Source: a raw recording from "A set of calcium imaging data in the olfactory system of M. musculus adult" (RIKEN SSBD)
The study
The authors use in vivo two-photon GCaMP imaging in adult mice to record olfactory sensory neurons, their axon terminals in glomeruli, and mitral/tufted cells, comparing activity during nasal airflow and during odors at several dilutions.

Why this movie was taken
It is one trial of many, in a series using benzaldehyde or valeraldehyde under periodic or continuous airflow. This one is labelled benzaldehyde 1:100 with periodic airflow, one artificial sniff per 0.6 s (odor, dilution and airflow inferred from file labels and signals). The signal is inferred to be mitral/tufted cell dendrites in glomeruli; GCaMP variant and genotype are not recorded. Both panels show the same 509 x 24 µm strip, 0.66 µm per pixel. Top: fluorescence in gray. Bottom: dF/F against the mean of 47-52 s; black no change, red +30%, yellow +80%, white +150% or more, blue -25%, cyan -50%. There are 207 frames, 0.106 s apart, each the mean of 3 scans, covering 47.0-68.8 s of a 76 s recording. Stimulus times are not recorded; odor onset near 54 s is inferred from other sampled trials, and the offset is unknown. There is no motion or bleaching correction, and the dF/F panel is blurred by 4 µm.

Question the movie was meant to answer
Does fluorescence along the strip change with artificial sniffs and odor, and if so where, when and in which direction?

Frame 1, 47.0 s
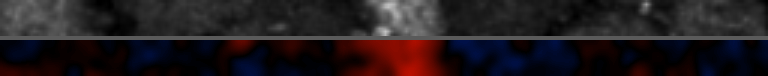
Mitral and tufted cells, the output neurons of the olfactory bulb, probably supply this GCaMP signal through their apical dendrites. Each cell sends one tuft into a single glomerulus, where axons of sensory neurons sharing one odorant receptor release glutamate onto it. Local interneurons, from periglomerular and short-axon cells to granule cells, shape this drive and can quiet a glomerulus while its neighbour fires. In other work, patterned airflow alone drives sensory axons in about half of all glomeruli [PMC13116878], so sniffing can pace the bulb. Here an artificial sniff every 0.6 s sets that rhythm, and benzaldehyde will later be added, testing whether odor strengthens, reshapes or suppresses it in each glomerulus.

For now, before the inferred odor onset, one glomerulus-sized domain near mid-strip is active: its calcium stands roughly 15-25% above its own 47-52 s mean, across about 45-60 µm. Its tufts are also the brightest at rest, perhaps from higher tonic calcium or denser GCaMP. The neuropil on both sides stays close to its mean, with only weak patches either way that could be noise. Such confinement suggests input to one glomerulus, probably a sniff response or spontaneous burst; a single frame cannot tell which.

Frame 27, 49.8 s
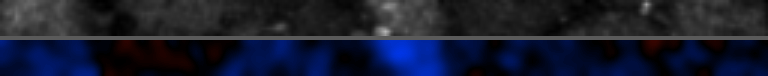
Calcium in at least two glomeruli rises and falls once every 0.6 s before the inferred odor onset, so the artificial sniff probably drives receptor-neuron glutamate release onto the mitral/tufted tufts. The mid-strip glomerulus peaks near 47.1, 47.7, 48.3, 48.9 and 49.5 s, about 15-25% above its mean, with troughs 20-25% below it between. The domain at the strip's far end swings almost as far, within about 0.05 s of it, too short a lag for one frame to resolve. Airflow is the likely cause, because this rhythm is absent before odor in a trial of the same strip under continuous airflow. A third domain, at the opposite end of the strip, follows weakly, by about 8% either way.

Tissue between the first two does the opposite: it rises about 5% while they are low, most clearly near 48.0 s. Receptor differences or local inhibition could set such timing. Dips below a mean that includes the peaks need not be inhibition; here they are simply the interval between sniffs.

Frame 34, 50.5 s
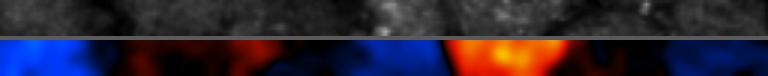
A third glomerulus, next to the mid-strip one, ignites abruptly: its tufts sit slightly below their mean at 50.3 s, then reach roughly 40-60% above it by 50.4 s and climb slightly by 50.5 s. The whole domain, about 65-80 µm wide, rises within one frame and stops sharply at its neighbour, while the bright puncta stay in place, so this is not tissue movement. It stayed quiet during every earlier sniff, including the mid-strip rise at 50.0 s. This is probably an intermittent glomerulus-wide burst; in slices, glutamate spillover and gap junctions synchronise such bursts among tufts. It begins about 0.3 s after a mid-strip peak, so a sniff could still have triggered it.

The mid-strip glomerulus rises at 50.0 s and falls by 50.3 s, before the burst, so its trough needs no lateral inhibition. The end domain rises and falls with it, near its mean at 50.3 s and below it by 50.4 s, keeping a lag shorter than one frame. Tissue between them stays slightly raised at 50.3-50.4 s, again suggesting a later phase.

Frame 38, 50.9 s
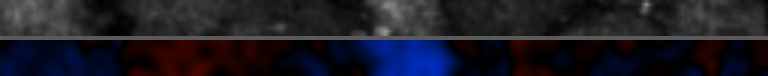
The third glomerulus's burst ends quickly: its tufts fall from roughly 50% above their mean at 50.5 s to about 20% by 50.7 s and near the mean by 50.9 s, with a central spot staying highest. Drive has probably stopped, leaving pumps and exchangers to clear calcium. So fast a fall also implies a quick indicator. The next sniff-aligned moment, near 51.0 s, is still to come, so a sniff-triggered origin remains open.

The mid-strip glomerulus rises again at 50.6 s, one 0.6 s cycle after 50.0 s, peaks about 20% up at 50.7 s and is in trough by 50.9 s. This peak matches the one before the burst, so the neighbour's burst neither silenced nor visibly damped it. The end domain follows closely, crossing its mean by 50.7 s and still raised at 50.8 s, when the mid-strip glomerulus is already near its mean; the lag is real but probably under 0.1 s. Tissue between them dips at 50.7 s and recovers by 50.9 s, nearly opposite in phase, as receptor timing or interneuron inhibition could produce.

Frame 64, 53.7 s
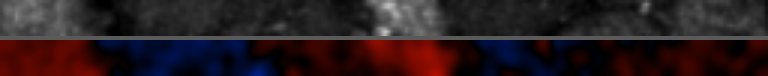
The mitral/tufted tufts keep following the artificial sniff, with no sign yet of an odor response. The mid-strip glomerulus peaks near 51.3, 51.9, 52.5, 53.1 and 53.7 s, about 15-25% above its mean, and falls 20-25% below it between. Every sniff is answered with little change in size, so receptor drive from airflow is steady over these five cycles. The bright end domain follows within a fraction of a frame.

Tissue beside the end domain is about 5% low at 51.3, 51.9 and 53.7 s and slightly raised near 52.3 and 52.7-52.9 s. The changes are small but recur with each sniff, which strengthens an opposite phase, whether from receptor timing or local inhibition.

A narrower domain, about 40 µm wide, rises 15-20% at 51.3 s but not at 51.9 s: probably an intermittent burst. Neither flank of the mid-strip glomerulus repeats the 50.5 s burst, so if sniffs trigger it they do so only occasionally.

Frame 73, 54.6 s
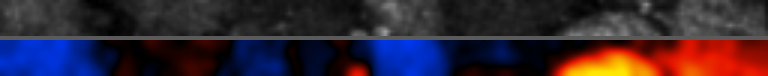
Odor drive has probably arrived. Between 54.5 and 54.6 s, the tufts of one glomerulus, whose domed border bulges into the strip, go from near their mean to roughly 60-80% above it, across about 60-70 µm. The domain beyond it rises about 30%. Both exceed their earlier sniff fluctuations, near the inferred odor onset, so benzaldehyde is probably activating their receptor neurons. An intermittent burst cannot be excluded until later sniffs repeat it.

Such a burst comes just before: at 54.1 s the third glomerulus rises briefly to nearly +20%, six sniff cycles after its 50.5 s peak. The two share a sniff phase, so a sniff may gate these occasional bursts.

The mid-strip and bright end glomeruli keep the airflow rhythm: both are low at 54.0 s, raised at 54.3 s and low again at 54.6 s. The odor-like rise thus falls in their trough, about 0.3 s after the mid-strip peak, perhaps reflecting odor delivery or slow cAMP-based transduction. Their 54.6 s dip, no deeper than at 54.0 s, arrives on schedule and needs no lateral inhibition.

A spot about 12 µm wide beside the mid-strip glomerulus also rises, possibly a juxtaglomerular cell body.

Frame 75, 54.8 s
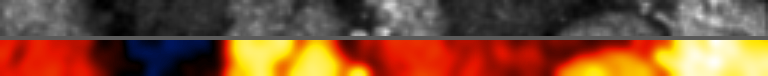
Odor drive now recruits several glomeruli one after another, making benzaldehyde a more likely cause than an isolated spontaneous burst. The domed glomerulus leads, near +90-100% at 54.7 s, but falls to about +60-70% by 54.8 s. The domain beyond it climbs from about 30% to about +100% and then +125%. Two adjoining domains on the far side of the mid-strip glomerulus go from near or below their mean to about +20% and then about +90-100%, with a less active seam between them: two glomeruli, or lobes of one. Receptor affinity, transduction latency and local inhibition could each set this order. The early fall of the dome may be brief receptor input or feedback inhibition.

The mid-strip glomerulus rises by 54.7 s and reaches just over +30% at 54.8 s, somewhat above its earlier sniff peaks, while the bright end domain follows by 54.8 s. Odor drive has not erased the airflow rhythm and may add a little to it. The third glomerulus also lifts weakly, to about +20%.

The small spot rises to about +60-70% one frame before the paired domains, consistent with a separate juxtaglomerular cell. Tissue beside the end domain stays slightly below its mean, so recruitment is selective so far.

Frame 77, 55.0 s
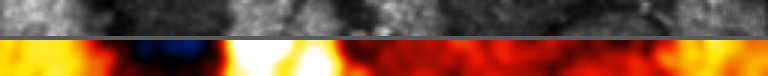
Odor drive is now shifting across glomeruli rather than raising them all together. The paired domains climb from about +90% to nearly +150%, close to the top of the scale, by 54.9-55.0 s. The dome drops to about +25-30%, and the domain beyond it, highest at 54.8 s, falls to roughly +70%. Different odor latencies probably stagger these peaks; feedback inhibition could shorten the early ones.

The bright end domain jumps from about +30% to +70-80% by 54.9 s and +80% at 55.0 s. Its timing fits its lagged sniff response, but the size suggests odor has been added to airflow drive. A narrow fringe beside it also brightens, perhaps tuft edges or juxtaglomerular processes. The mid-strip glomerulus, by contrast, tops out near +33%, only modestly above its earlier sniff peaks, and is falling by 55.0 s, so odor adds little to its drive.

The third glomerulus shows a weak, broad rise of its own, to about +35% at 54.9 s, that is already fading by 55.0 s: probably a first, small odor response.

The small spot fades while the paired domains stay high, supporting a separate cell. Tissue beside the end domain remains at or slightly below its mean, without deepening suppression.

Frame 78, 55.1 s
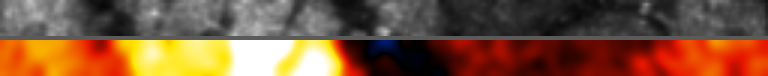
The tissue beside the bright end domain now joins the odor response, late and as a glomerulus-sized unit. Its tufts jump within one frame from their mean to roughly +80-110% across about 65-70 µm, about half a second after the dome began. Its recruitment is thus delayed rather than absent. The timing matches its late sniff phase, as 55.1 s falls seven cycles after its recovery at 50.9 s. Odor drive has probably amplified that existing phase. Slow receptor transduction could delay it, as could early inhibition that then lifts; the abrupt, domain-wide start suggests tufts recruiting one another.

The paired domains hold near +130-150%, where the scale hides further change, although the seam between them is falling. The end domain drops to about +50-60%, and the domain beyond the dome to about +40%, so their first odor responses are waning. The mid-strip glomerulus returns to its mean, an on-schedule fall that needs no lateral inhibition from its strongly active neighbours.

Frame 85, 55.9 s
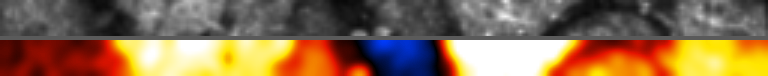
Most recruited glomeruli now repeat their odor responses once per artificial sniff, which makes isolated spontaneous bursts unlikely and benzaldehyde drive more likely. The dome peaks again at 55.4 s, lower than before, perhaps through feedback inhibition or adaptation, and rises once more by 55.9 s. The domain beyond reaches about +140% at 55.5 s, about 0.1 s behind the dome. The end domain peaks near 55.6 s, and the tissue beside it near 55.3 and 55.8 s, so each keeps its own phase.

The third glomerulus ignites last: after its weak rises on the first sniffs, its tufts jump from about +20% at 55.7 s to +135% at 55.8 s and the top of the scale by 55.9 s. Odor input probably had to accumulate over sniffs before the tufts recruited one another. The jump falls nine cycles after the 50.4 s burst began, so both may start at this glomerulus's preferred sniff phase.

The mid-strip glomerulus peaks at 55.5 s and falls to about 20% below its mean at 55.8 s, no deeper than before odor. Strong activity next door has therefore not visibly inhibited it. One paired domain stays high while the other wanes, favouring two glomeruli.

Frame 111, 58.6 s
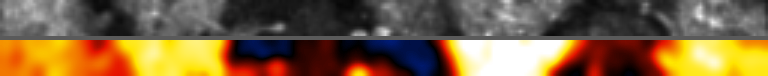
The odor response is narrowing: some glomeruli drop out while others stay driven, so benzaldehyde has probably not ended. Both paired domains fall to about +25-30% by 56.3 s and sit near their mean from 57.7 s. Because 57.7 s falls three cycles after 55.9 s, sniff phase cannot explain this loss; receptor adaptation or inhibition from interneurons could.

The third glomerulus does the opposite. Its tufts pass the top of the scale on every sniff, and the dips between climb from about +60% at 56.2 s to +100% at 56.8 s and +125% at 58.0 s. Each sniff thus adds to calcium left from the last, probably because slow receptor input and recurrent excitation outlast it.

The dome, the domain beyond it, the end domain and the tissue beside it keep cycling. The domain beyond holds peaks near +140%, while the end domain's peaks slide from about +85% to +60%, as adaptation in some receptors but not others could produce. The small spot also pulses with every sniff, to about +75-85%.

The mid-strip glomerulus still swings from about +15-20% to −25%, almost as before odor, so lateral inhibition from its bright neighbour is not evident.

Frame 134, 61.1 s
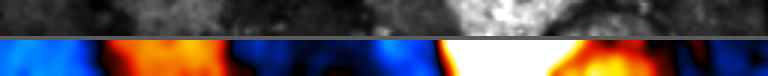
The odor has probably just ended, because glomeruli in different sniff phases abandon their cycles together at about 60.7 s. Ten odor responses had followed in the domain beyond the dome, one per sniff from 54.8 to 60.2 s; the eleventh fails and its tufts slide from about +135% to slightly below their mean by 61.0 s. The end domain, still +55% at 60.4 s, falls to about −35% by 61.1 s, and the small spot fades out. Sister trials of this strip also break off about six seconds after onset, which fits a fixed stimulus length better than adaptation.

The dome skips its expected response, then rises to about +70% at 61.1 s, some 0.3 s off its former phase. The tissue beside the end domain does not dip at 60.8 s but surges to about +135%. Released inhibition or off-responses could explain both; in other work, some mitral/tufted cells signal falling odor concentration [PMC6397952].

The third glomerulus stays beyond the scale, so its activity outlasts the odor, probably through recurrent excitation or lingering input. The mid-strip glomerulus still reached +15-20% from 59.1 to 60.3 s but misses its 60.9 s peak, staying near −20%: its drive weakens only now.

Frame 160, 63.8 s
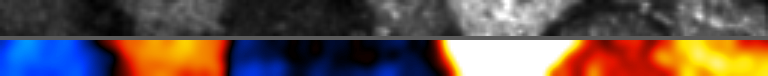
After the probable end of the odor, the glomeruli settle into a new pattern. The domain beyond the dome recovers: its sniff peaks return at about +30% at 61.6 s and reach +75-90% from 62.1 s. The dome also strengthens, to about +95-110%, above all its later odor peaks. During odor it led the domain beyond by about 0.1 s; now it follows by about 0.2 s and is low when the mid-strip glomerulus peaks. So shifted a phase, with airflow timing unchanged, suggests released inhibition or an off-response rather than continued odor drive.

The tissue beside the end domain wanes, its peaks sliding from about +125% at 61.4 s to +65% at 63.7 s. The end domain lies flat near −40% until about 62.6 s, then regains a small sniff rhythm between roughly −25 and −40%. The mid-strip glomerulus keeps swinging with airflow, but around a mean about 20% lower than before, from about −5 to −35%. Adapted receptor neurons that release less glutamate, or lasting interneuron inhibition, could lower both.

The third glomerulus still tops the scale, but its raw fluorescence peaks near 62 s and dims from 62.9 s, so its self-sustained activity is probably running down.

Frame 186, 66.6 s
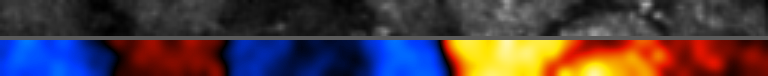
The third glomerulus is finally losing the activity that held its tufts at high calcium for several seconds after the odor probably ended. In the dips between its sniff peaks, its tufts stand near +140% at 64.8 s, +130% at 65.3 s, +105% at 65.9 s and +95% at 66.6 s. They still rebound to the top of the scale between, so each sniff now adds to a weakening sustained component. Fading recurrent excitation, clearing residual odor or growing inhibition could each explain this; bleaching alone would not spare the dome or let it rebound every cycle.

The tissue beside the end domain also wanes, its peaks falling from about +65% to +30%. The dome still swings between about +30% and +85-110%, about 0.2 s after the domain beyond it, so their altered timing after odor persists.

The mid-strip glomerulus keeps the airflow rhythm, and its peaks climb back from about −8% to its mean, while its troughs stay near −30 to −35%. The end domain's peaks lift from about −22% to −8%, so its sniff input was weakened rather than lost. These recoveries exclude bleaching as the main cause of the dip and fit receptor neurons regaining sensitivity, or easing inhibition.

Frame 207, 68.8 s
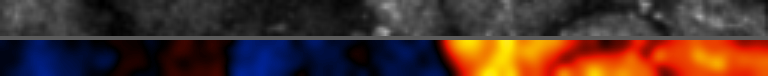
The bulb is moving back toward airflow-driven output as its activity after odor fades. The third glomerulus loses both its sustained calcium and part of its sniff peak: its dips fall from about +95% at 66.6 s to +60% at 68.4 s, and its peaks from near +150% to about +105% by 68.6 s. The tissue beside the end domain sinks to within about 10% of its mean.

The mid-strip glomerulus again exceeds its mean, to about +10% at 68.1 and 68.7 s, then drops to roughly −28% at 68.4 s, a swing close to its pre-odor size but centred about 10% lower. The end domain's rhythm widens to between about −5% and −26%. Recovering receptor input would explain both gains. Weaker lateral inhibition from the fading third glomerulus is possible too, although the mid-strip glomerulus was not suppressed while that neighbour first blazed during odor.

The dome and the domain beyond it keep their staggered peaks, but these shrink from about +80 to +60% and from +75 to +60%, so they too are running down. None of the strongly active three has returned to baseline when the movie ends, about eight seconds after the odor probably stopped.

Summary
Mitral/tufted cells, the probable GCaMP source, collect receptor-neuron glutamate in glomeruli, where local interneurons shape the drive. Before odor (47.0-54.5 s), calcium in the mid-strip glomerulus swings about 20% either side of its mean once per 0.6 s sniff, with the bright end domain about 0.05 s behind. A third glomerulus bursts briefly at 50.4 s and weakly at 54.1 s. From 54.6 s, probably under benzaldehyde drive, recruitment is staggered: first the dome and the domain beyond it, then the paired domains and end domain, the tissue beside the end domain at 55.1 s, and the third glomerulus, strongly, by 55.8-55.9 s. Most of these responses repeat with sniffs; the paired domains return near their mean by 57.7 s. At about 60.7 s the pattern breaks at once, probably because odor ends: the end domain falls to about −40%, the domain beyond the dome pauses and then resumes, the dome shifts phase, and the mid-strip glomerulus cycles around a mean 20% lower. The third glomerulus stays beyond +150% for about four more seconds, then weakens. By 68.8 s the mid-strip and end domains have partly recovered, while the third glomerulus, the dome and the domain beyond it remain raised.

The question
Largely answered. Fluorescence does change along the strip, in separate glomerulus-sized domains. Airflow rhythm is clearest in the mid-strip glomerulus (raised at 50.0, 50.7 and 53.7 s; low at 50.9 and 54.6 s) and the end domain; it is absent before odor in a continuous-airflow trial of the same strip. Odor-like increases begin at 54.6 s and spread through 55.0, 55.1 and 55.9 s. Clear decreases come only after about 60.7 s, in the end domain (61.1 s) and the mid-strip glomerulus; during odor the mid-strip troughs stay near −25%, as before. The 61.1 s frame shows both directions at once. Odor offset near 60.7 s is inferred, not recorded: ten odor responses precede it, and a repeat trial breaks off after the same six seconds. Bleaching cannot be the main cause of the decreases, which start abruptly and recover. No odorless trial was checked, so attribution to benzaldehyde still rests on timing.

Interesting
1. Glomeruli occupy different sniff phases, and the dome changes its phase when odor probably ends: it leads the domain beyond it by about 0.1 s during odor and follows by about 0.2 s afterwards. I am confident of the shift, which a repeat trial shows too, and unsure of its cause; released inhibition or an off-response could do it. Record airflow and odor valve times, vary odor duration, and image receptor terminals alongside tufts.

2. The third glomerulus responds weakly at first, ignites over a second after the dome, then outlasts both the sniffs and, probably, the odor. Input may build up until recurrent excitation sustains it. The timing is clear, though scale saturation hides its detail; the mechanism is a guess. Compare receptor-terminal calcium or glutamate imaging with tuft calcium, across dilutions and odor durations.

3. The mid-strip and end glomeruli fall below baseline after odor, not during it, and then recover over seconds. Adapted receptor neurons or lingering inhibition could explain this. Lateral inhibition from the third glomerulus alone is unlikely for the mid-strip one, whose troughs did not deepen while that neighbour was first strongly active. Image receptor terminals after odor, block GABA receptors locally, or activate the third glomerulus optogenetically.

